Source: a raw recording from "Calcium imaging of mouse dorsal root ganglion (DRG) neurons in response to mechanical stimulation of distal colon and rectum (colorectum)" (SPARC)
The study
The authors record mouse dorsal root ganglia (DRG) kept alive ex vivo and still connected to the colorectum, while stimulating the colorectum mechanically (distension, mucosal shear) and then chemically, to characterise colorectal sensory neurons and locate them among ganglia.

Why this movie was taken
It is one of many recordings made to survey responses ganglion by ganglion; it was not chosen for what it shows and may be uneventful. It shows the T12 ganglion of a male mouse, 22.8 weeks, zymosan group. VGLUT2 sensory neurons express GCaMP6f (brighter when calcium rises); widefield. Only a small share of a ganglion's neurons serve the colon. The stimulus, read from the file name, is fluid flow along the colorectal lining; onset times are not recorded. Top: fluorescence, reduced in size. Bottom: same field, aligned, each spot's rise over baseline relative to its surroundings (black none, white 4%), lightly smoothed; it hides field-wide changes, and movement, focus shifts or debris can light it up. Rings or crescents are probably dust. 175 frames, 0 to 34.8 s, about 0.2 s apart, one kept in 12, so brief events can be missed. Scale not recorded; the record's pixel size and frame rate do not fit this file.

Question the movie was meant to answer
Do any neurons in this ganglion change calcium during the mucosal shear recording, and if so where and when?

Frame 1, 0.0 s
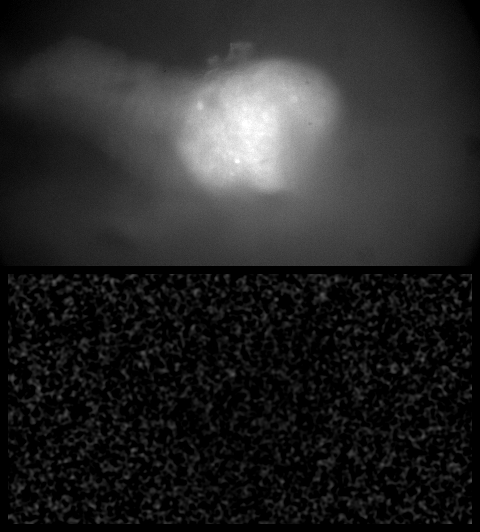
The T12 dorsal root ganglion houses cell bodies of sensory neurons whose axons run out to the body and centrally to the spinal cord; here some are still connected to the colorectum. In colonic afferents generally, flow along the lining bends or stretches nerve endings, opens mechanically gated channels and, if the depolarisation reaches threshold, sends spikes toward the cord. A spike that also invades the soma opens voltage-gated calcium channels, and GCaMP6f in the VGLUT2 neurons brightens within a fraction of a second, then fades more slowly. The recording asks which somata, if any, do this during mucosal shear. Zymosan, an inflammatory agent, may have sensitised these endings, but one ganglion cannot show that.

Most of the ganglion is quiet at the start, with one possible exception. A compact spot inside it, between the dimmer strand's entry and the centre, already stands a little over 1% above its baseline, the strongest point in the ganglion, though this first frame is noisy and it needs to persist before it counts as a neuron. The rounded body glows with resting GCaMP6f from many overlapping somata, while the strand is probably nerve or root, where axons hold little reporter. A few other somata, near the strand and toward the opposite margin, stand out at rest, which could mean more reporter, higher resting calcium or a shallower position; none of them is rising. Such sparse activity would be unsurprising, since few T12 neurons serve the colon.

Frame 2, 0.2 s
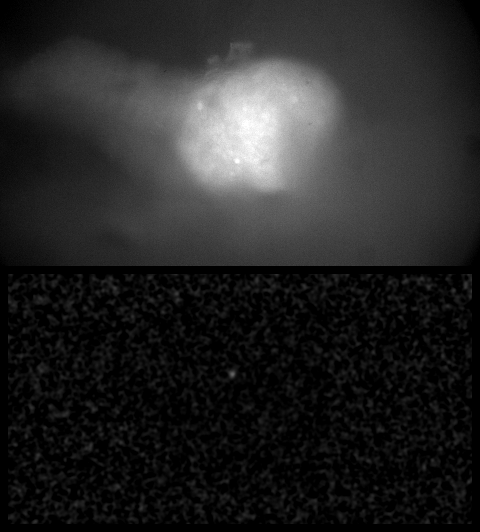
One soma probably carries raised calcium already. The compact spot inside the ganglion, between the strand's entry and the centre of the body, now stands at roughly 1.5% over baseline, nearly three times the strongest fluctuation elsewhere in the ganglion, and in the same place as at 0.0 s. Persistence across two frames favours a real source over random flicker. Because the signal is up from the first frame, the cell was probably active before recording began, and its true onset is not seen.

If it is a neuron, a few spikes reaching its soma would probably suffice. In widefield, glow from neighbouring somata dilutes a single cell's change, so its true rise could be larger. It is not one of the somata that stood out at rest, so high resting brightness is not needed for a detectable response. Neighbours stay silent. Shear, spontaneous firing or slight local movement could each explain it, and without an onset time the cause stays open.

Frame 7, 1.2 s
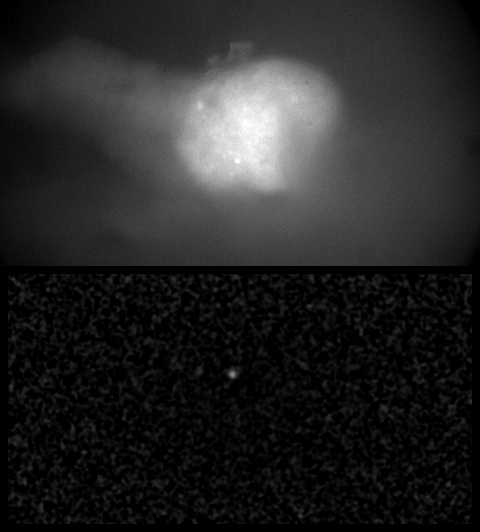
One soma is probably in a slow calcium rise, which strengthens the tentative reading at 0.2 s. Its signal stays near 1.5% over baseline until about 0.6 s, then climbs to a little over 2% by 1.2 s, in the same place and with a compact, round outline that suits a single cell body.

The pace is informative. In other neurons, GCaMP6f jumps within a fraction of a second after a brief burst, then decays. A climb over half a second or more without a fall fits repeated spikes instead, each admitting calcium before the soma has pumped out the last load. That is my inference, since the frames do not resolve spikes.

Local movement is less likely, because no other structure in the ganglion lights up with it, but a slow focus shift at this cell remains possible. Its neighbours stay within noise, so any activity is confined to one neuron, and whether shear drives it is still unknown.

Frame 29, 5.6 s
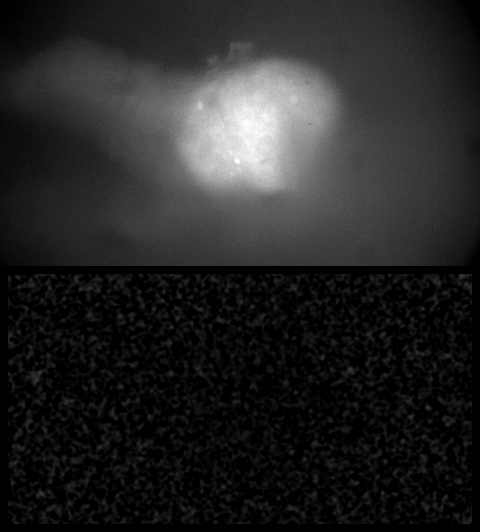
The active soma has almost returned to baseline, so its calcium rise was a transient lasting at least five seconds. Its signal peaks near 2.5% at 1.8 s, dips to about 1.4% at 2.4 s, recovers to 2.3% by 3.4 s, then falls through 1.4% at 4.2 s to a trace near 0.5% from 4.8 s. The dip and recovery suggest intermittent firing rather than the steady build-up I proposed at 1.2 s: calcium falls when spikes pause and rises when they resume. Once firing stops, pumps and mitochondria probably clear the load; the decline over one to two seconds fits the recovery of GCaMP6f measured in DRG somata (PMC6513768).

A second neuron fires briefly. Just beyond the active soma, toward the ganglion's centre, a separate spot jumps to about 1.2% at 3.0 to 3.2 s and is fading at 3.4 s. This abrupt rise and quick fall suit one spike or a very short burst. The same place flashes in other recordings of this ganglion, which favours a real soma over noise. The two cells need not be coupled: the neighbour stayed silent through the larger first peak.

The ganglion's outline and resting somata look unchanged, so movement is unlikely. The main soma was raised from the start, so its onset may predate the recording, and the fall cannot be tied to flow stopping.

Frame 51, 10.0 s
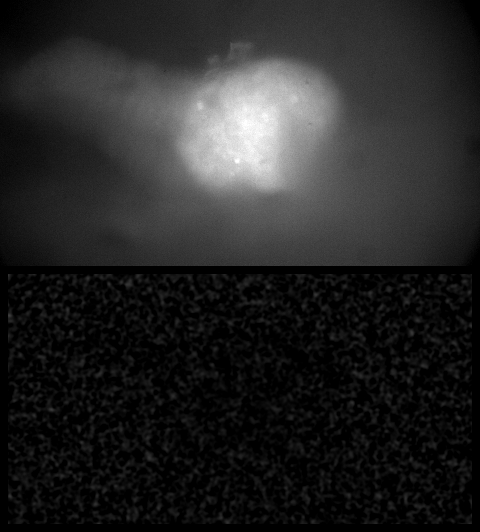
The ganglion is almost silent from 5.6 to 10.0 s. The soma that was active earlier loses its last trace of signal by about 6.5 s, and the neighbour that flashed beside it does not fire again. Near 9.0 s the first soma may rise once more, to about 0.6% for half a second, which could be a single spike but is too close to noise to count.

The relative noise is, if anything, lower over the bright ganglion than over the dim surroundings, so a sustained rise of about 2% like the earlier one should have shown. A deep cell diluted by its neighbours' glow, or a transient falling between sampled frames, could still be missed.

From about 8.4 s the whole tissue starts to tremble very slightly and the field's brightness begins to flicker. Flow shaking the preparation could do this, so it may mark shear starting, but that is a guess. If it is right, the early firing came before the stimulus and was spontaneous, and the first second or two of flow recruited no clear response. If flow was instead on throughout, adaptation of the endings could explain why the neuron fell silent.

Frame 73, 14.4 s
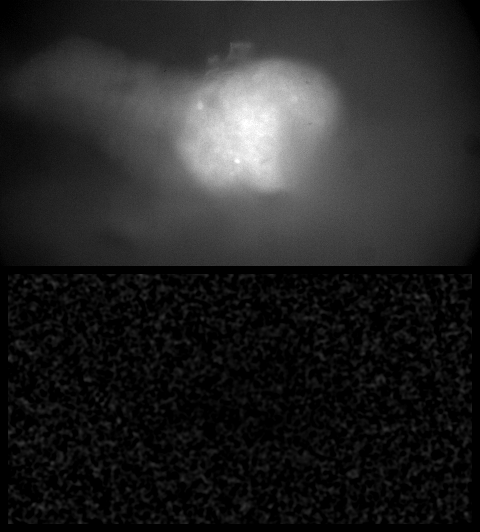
The ganglion stays silent from 10.0 to 14.4 s. The soma that was active early on lies flat at its baseline, and no other neuron shows a compact rise that persists; the specks over the ganglion are no stronger than those outside it. The somata stay as sharp as before, so lost focus does not explain the silence.

The early activity is now followed by about nine seconds without a clear repeat. Steady or regularly recurring bursts of that size therefore look unlikely in this neuron, though sparse spikes might add too little calcium to show.

The slight tremor of the tissue continues. If it reflects flow, about six seconds of shear have recruited no detectable VGLUT2 neuron here. In earlier work, mucosal afferents of the colon are quiet at rest and answer light stroking with a brief burst (PMC6288476), so a shear-sensitive cell would be expected to respond early. If flow has not started, this silence is simply resting behaviour.

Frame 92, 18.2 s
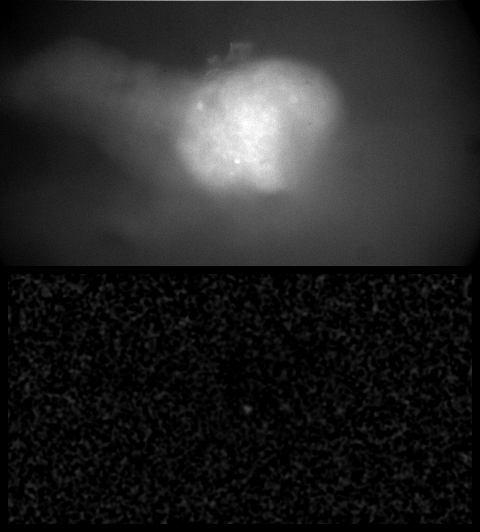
A second site has become active: a neuron just off the centre of the ganglion, on the side nearer the bright resting soma by the far margin. It lies several soma widths from the neuron active early on, so it is a different cell. Its signal first rises at about 15.8 s, reaches 0.7% at 16.4 s and is lost by 17.0 s; it returns from 17.4 s and climbs to about 1% at 18.0 to 18.2 s.

The second rise builds over about 0.8 s and stays in the same place in successive frames, which noise elsewhere in the ganglion does not do. A few spikes in two groups, each invading the soma and opening calcium channels, would fit; the later group was probably longer or faster. The low amplitude and slightly blurred outline suggest a deeper soma, diluted by the glow above it.

Its neighbours remain silent and the tissue only trembles slightly, as it already did during the silence, so movement alone is an unlikely cause. Shear and spontaneous firing remain possible. If the tremor marks flow, this cell took more than seven seconds to respond, which is late for a touch-sensitive mucosal ending.

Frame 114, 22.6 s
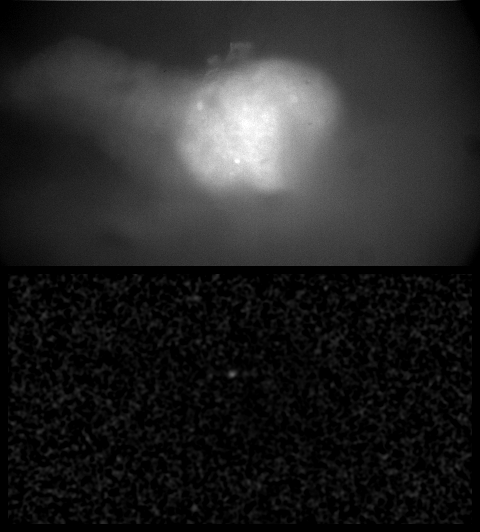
The ganglion has moved from long silence to sparse, staggered activity in three neurons. The soma near the centre stays near 1% to 18.4 s, drops at 18.8 s, returns from 19.2 to 20.4 s and is lost by 21.0 s, as expected of intermittent bursts.

Nearer the strand, beside a bright resting soma, another neuron rises from 19.6 s, peaks near 1.4% at 20.8 s, dips, peaks again near 1% at 22.0 s and is halved by 22.6 s. It lies in the same place as a soma that reaches much higher calcium in other recordings of this ganglion, so it is a real cell rather than an edge of its bright neighbour.

The third is the neuron active at the start, now firing again at exactly its earlier position. It leaves baseline at 21.0 s, passes 1% by 21.8 s and reaches about 1.6% by 22.6 s, as expected if spikes keep adding calcium.

Their different timings argue against one drifting particle or whole-tissue movement. Flow recruiting endings with different thresholds or locations could produce such clustering. So could chance overlap of spontaneous firing, which the early activity shows the third neuron can sustain, at least if flow had not yet begun then.

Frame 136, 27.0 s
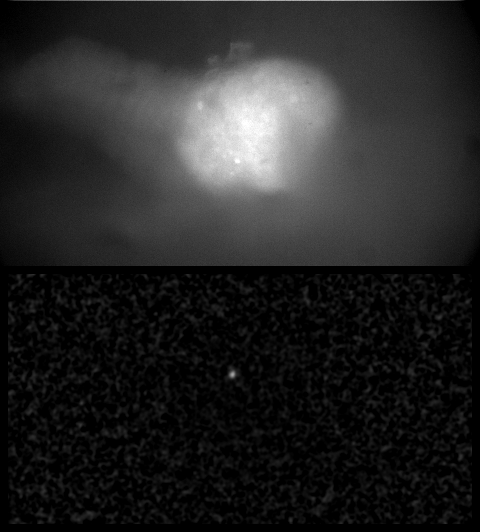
One neuron now sustains its calcium rise while the others fall silent. The soma between the strand's entry and the centre stays raised throughout, from about 1.6% above baseline at 22.6 s, through a slight dip at 23.2 s, to about 2.5% at 25.2 s, back to 1.7% at 25.8 s and up again to about 2.6% at 27.0 s, its highest so far. GCaMP6f in DRG somata usually recovers within one to two seconds of a spike and sums above about one spike every two seconds (PMC6513768), so repeated spikes are probably still admitting calcium about as fast as, or faster than, the soma clears it. The slow waxing and waning suggests a varying firing rate.

The soma nearer the strand fires once more, reaching about 0.8% at 23.0 s, and is gone by 23.8 s. The soma near the centre shows at most brief weak flickers. Recruitment is therefore not spreading, which weakens my suggestion at 22.6 s that flow was engaging several neurons.

The fixed, compact signal favours a cell over movement, and this soma was silent during most of the tissue tremor, so trembling alone cannot light it. A slowly adapting response to shear would fit, but so would ongoing spontaneous discharge.

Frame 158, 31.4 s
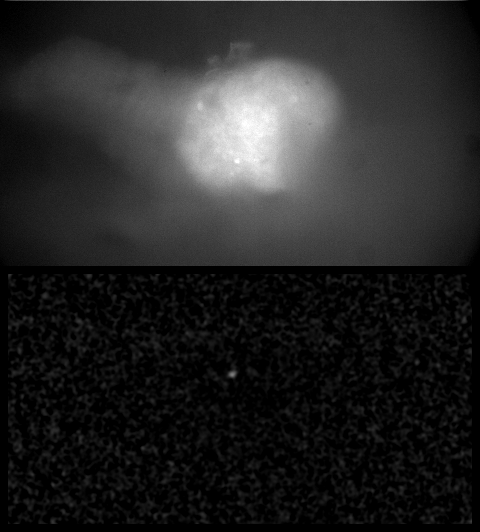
The same neuron keeps its calcium raised, now for more than ten seconds, but the rise has eased. Its soma peaks at about 2.8% above baseline at 27.4 s, the highest of the recording so far, drops to 1.7% by 28.6 s, then fluctuates between about 1.5 and 2%. GCaMP6f would normally fall well within this time after a single burst, so spikes are probably still replenishing somatic calcium, perhaps at a lower rate. Repeated dips and recoveries within about a second fit firing in uneven groups better than one slowly clearing load, although mitochondrial release could add to the plateau.

The tissue tremor that began near 8.4 s fades at about 30.5 s, yet the neuron is still active. If that tremor marks flow, this discharge began some twelve seconds into the stimulus and outlasts it, so it is poorly locked to shear; spontaneous firing or a slow after-discharge would then fit better than adaptation to a steady stimulus.

A sustained local focus shift is unlikely, because the signal does not change when the tremor stops. No other soma shows a persistent rise, so detectable activity is confined to this one VGLUT2 neuron.

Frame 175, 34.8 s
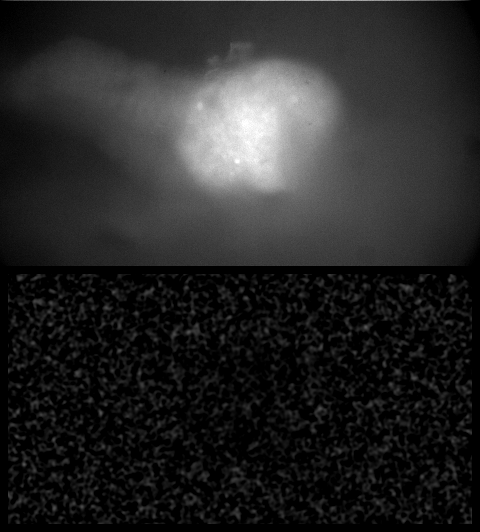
The active neuron has returned almost to baseline, ending a calcium rise of about twelve and a half seconds. Its soma stays near 1.8% above baseline through 32.8 s, drops to 1.4% by 33.2 s and about 0.5% by 33.6 s, leaving a faint trace. This fall within about a second resembles the end of the early transient. It suggests that the cell clears calcium quickly once firing stops, so repeated spikes probably sustained the plateau. That weakens my suggestion at 31.4 s that mitochondrial release helped prolong it.

No other neuron takes over. The stronger speckle at 34.8 s also covers areas outside the ganglion, so it is noise rather than recruitment.

The recording therefore shows one prolonged response, from about 21.0 to 33.6 s, in the same soma that was active for the first five seconds, and brief, weaker activity in three other neurons. The discharge ends about three seconds after the tissue tremor does, so even if the tremor marks flow, the end of shear did not stop it promptly. The end of a spontaneous burst explains the silence most simply. Without stimulus times, shear sensitivity remains unproven.

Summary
VGLUT2 sensory neurons in the T12 ganglion report spiking when spikes invade their somata, open calcium channels and brighten GCaMP6f. Shear can trigger such spikes at colorectal endings. Here, activity was sparse. One soma, between the strand's entry and the ganglion's centre, was already raised at the start, peaked near 2.5% over baseline at 1.8 s, dipped, recovered and had nearly faded by 4.8 s. A neuron beside it flashed once at 3.0 to 3.4 s. The ganglion then stayed quiet until about 16 s, when a soma near the centre became intermittently active (to 20.6 s), followed by one nearer the strand (19.6 to 23.4 s). The first soma fired again from 21.0 s, peaked near 2.8% at 27.4 s, sagged and fell by 33.6 s. Its position is identical in both episodes, so they belong to one neuron, firing repeatedly and clearing calcium within one to two seconds once firing stopped. No lasting spread to neighbours was detected.

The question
Yes, neurons changed calcium. One did so clearly, between the strand's entry and the centre, from 0.0 to about 4.8 s and from 21.0 to 33.6 s; 27.4 s shows it best, against silence at 14.4 s. Three others responded weakly but above the noise: beside the first (3.2 s), near the centre (15.8 to 20.6 s) and nearer the strand (19.6 to 23.4 s). Movement is unlikely, because the main soma was active before, during and after a slight tissue tremor and silent through much of it. Whether flow caused any of it is not shown. That tremor (about 8.4 to 30.5 s) may mark flow; if so, the main neuron fired before it, ignored its first twelve seconds and outlasted it. Weak, deep or brief responses could be missed.

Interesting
1. The main neuron looks spontaneously active. The same spot lights up in the three other recordings of this ganglion that I checked: another shear run, where it rises within two seconds of a similar tremor, and two distension runs, where it is already raised before the tissue first shifts. Mucosal colonic afferents are normally quiet at rest (PMC6288476), and colonic inflammation raises spontaneous firing in mouse DRG neurons (PMC4602093), so zymosan may contribute, but the cell may not serve the colon at all. I am confident it is one cell and moderately confident its firing is not locked to shear. Time-stamped flow with long no-flow periods, in zymosan and control mice, would test this.

2. The long rise waxed, sagged and ended within about a second. Varying firing that stops abruptly fits better than slow calcium release, with moderate confidence. In this type of preparation GCaMP6f resolves single spikes up to about 4 Hz at 100 frames per second (PMC6513768), so analysing every frame could test it; blocking mitochondrial or store release would test the alternative.

3. The adjacent neuron flashed once while the main soma was active early, but not during its much longer second discharge, and in other recordings it fires while the main soma is silent. Colonic inflammation increases gap-junction coupling among satellite glia (PMC4602093), but nothing here requires coupling. Weak coupling would be hidden by widefield glow and local background subtraction, so confidence is low. Confocal imaging while stimulating one soma, with and without gap-junction blockers, would test it.

